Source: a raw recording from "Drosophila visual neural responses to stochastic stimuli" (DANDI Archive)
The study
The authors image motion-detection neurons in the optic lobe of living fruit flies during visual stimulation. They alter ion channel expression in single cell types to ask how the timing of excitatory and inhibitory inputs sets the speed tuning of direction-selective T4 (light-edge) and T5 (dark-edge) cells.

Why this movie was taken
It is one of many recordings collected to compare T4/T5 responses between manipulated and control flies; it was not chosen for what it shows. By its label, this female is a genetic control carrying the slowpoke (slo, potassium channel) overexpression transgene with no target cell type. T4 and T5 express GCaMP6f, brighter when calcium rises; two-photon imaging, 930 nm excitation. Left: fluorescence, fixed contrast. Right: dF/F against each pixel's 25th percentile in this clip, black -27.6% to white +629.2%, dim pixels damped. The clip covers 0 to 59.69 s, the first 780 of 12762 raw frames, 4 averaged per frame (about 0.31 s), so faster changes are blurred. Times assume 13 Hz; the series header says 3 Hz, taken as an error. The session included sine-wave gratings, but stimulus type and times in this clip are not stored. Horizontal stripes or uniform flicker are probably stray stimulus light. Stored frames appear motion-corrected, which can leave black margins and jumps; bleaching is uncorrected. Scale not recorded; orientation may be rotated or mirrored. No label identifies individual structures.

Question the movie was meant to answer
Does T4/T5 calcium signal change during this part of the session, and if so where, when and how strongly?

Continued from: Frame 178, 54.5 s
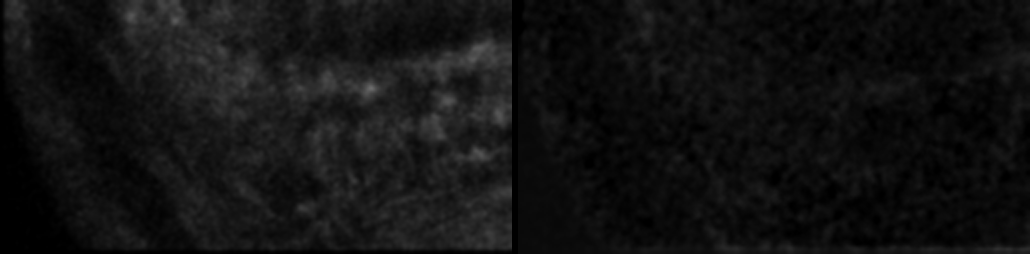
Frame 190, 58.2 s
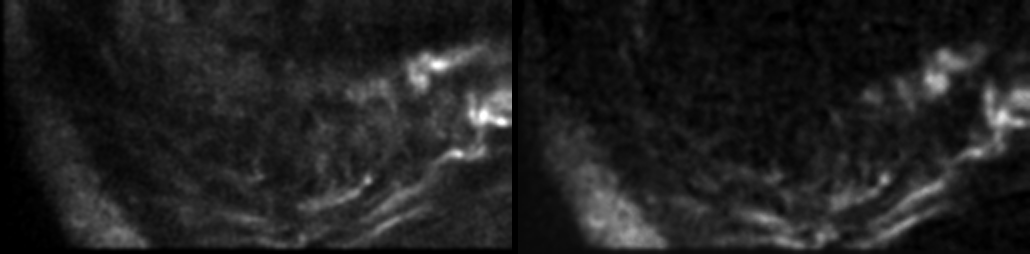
A strong new response starts in T4/T5 cells at the inner neuropil's far end after about 2.5 s of near rest, broken only by a weak brightening at the opposite margin. Faint fibres appear at 57.2 s, 12 s after the last onset, so the stimulus cycle probably continues. By 57.5 s a branched cluster in the lower strip is strongly active, together with long fibres curving toward the edge band. By 58.2 s the fibre nearest the cluster is brighter, and calcium has risen in the upper strip and the band's lower stretch.

The pattern closely repeats that of 8.3 s: the same far-end neuropil, curving fibres, band stretch and upper-strip cluster join in nearly the same order. The same cells are probably answering the same stimulus again. The return of the band, silent near 25 and 46 s, suggests that T4 and a light edge are again involved.

The fibre now runs almost continuously from the cluster toward the band, as a T4 axon from medulla to lobula plate would. The band's later visible rise does not contradict this, since the first cells' dendrites may lie outside the field. Some resting spots fade as fibres appear, so a focal shift may contribute, but the upper strip brightens in place.

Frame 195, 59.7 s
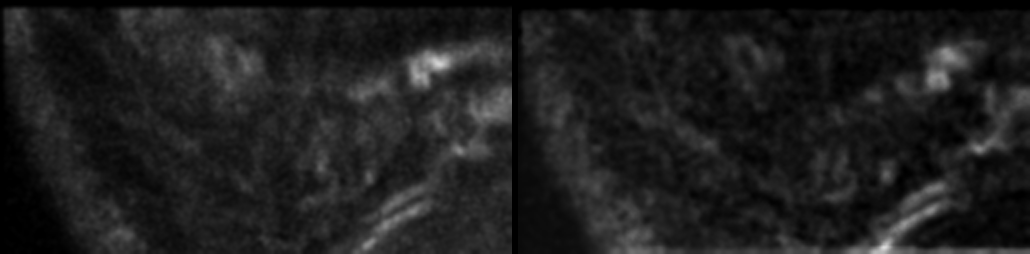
T4/T5 calcium passes from the far-end lower cluster to the upper strip, then declines across most of the field as the clip ends. The lower cluster fades steadily from 57.8 s while the upper strip's two spots climb to the top of the dF/F scale by 58.8 s, hold through 59.1 s, and fall by 59.7 s. They brighten and fade in place, as expected for brief drive followed by calcium clearance and GCaMP6f unbinding.

This is the 8 to 10 s response over again: the activity map at 58.8 s matches that at 8.9 s closely (spatial correlation 0.87), and the upper-strip cluster reaches almost the same peak, about +450%. The edge band's signal again starts in its lower stretch, where it is stronger than at 9 s, spreads upward by 59.1 to 59.4 s and weakens on the way, while a faint patch appears late in central neuropil as before. Such a faithful repeat after four cycles points to a stimulus that drives the same columns in the same order, without the full strong sweep of the 34 s wave.

Two parallel fibres brighten until 58.8 s and then hold while the lower cluster falls by more than half, so they may be axons of other, still active columns.

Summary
T4 and T5 neurons turn local light and dark edge motion into direction-selective calcium signals; neighbouring columns view neighbouring points in space, and axons reach four direction layers in the lobula plate [PMC5582866]. Here the population alternated between near rest and responses that began every 12.3 s or so, at 8.0, 20.3, 32.6, 45.2 and 57.2 s. After a brief general rise at 0.6 s, a weak reverse-order response at 8–10 s was followed by a strong forward wave through the inner neuropil's lower strip and the edge band (10.8–13.2 s) and a late far-end burst (14–15 s). Far-end cells were active from 20.3 s until a second forward wave crossed the lower strip with the band nearly silent (24–26 s). Reverse waves ran along the upper strip at 33–36 s, with the band, and at 45–48 s, without it. Far-end activity without a sweep came at 36–39 and 49–53 s. At 57–59.7 s the 8–10 s response recurred closely.

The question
Largely answered. T4/T5 calcium clearly changes, in the edge band, the two inner strips and the fibres between them. Strong sites reach +300 to +570% averaged over small groups, some points exceeding the +629% display limit; the band reaches nearly +600% at 12.3 and 34.5 s but stays near or below +60% along most of its length in the 24–26 and 45–48 s waves. A band site is active for about a second, far-end groups for several seconds. The regular onsets and repeated pattern, and similar timing of the main responses in two other controls and a Mi1-slowpoke fly, make visual drive much likelier than spontaneous activity for the main waves. Stimulus times are still not stored, so the clip cannot show which stimulus was used, measure speed tuning or test the manipulation. Focus shifts still affect fine fibres.

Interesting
1. The edge band joins some waves and not others: it is active at 8–13 and 33–36 s and nearly silent at 24–26 and 45–48 s, and the band in three other flies follows the same pattern. The band is probably the medulla layer of T4 dendrites, so light edges (T4) may alternate with dark edges (T5), whose dendrites lie in the lobula [PMC6797552]. Different fibres dominate the two kinds of wave. Moderately confident; if the band were lobula, the assignment would reverse. Test with single light and dark edges at known times and T4- or T5-only labelling.

2. Both forward waves ran mainly in the lower strip and both strong reverse waves in the upper strip, with or without the band. The strips are probably lobula plate layers preferring opposite directions. Moderate to fairly high confidence; weaker signal in the other strip, as at 46 s, is the main caveat. Test with gratings in four directions and a layer marker.

3. Far-end cells fluctuate for seconds without a sweep, in the upper strip at 20.3–26 s and the lower strip at 36–39 s. Motion along another axis or edges near their receptive fields could hold them active, but two other controls show no clear 36–39 s burst, and tissue movement may add to it. Low confidence. Test in darkness and with timed stimuli, imaging a volume with a calcium-insensitive marker.

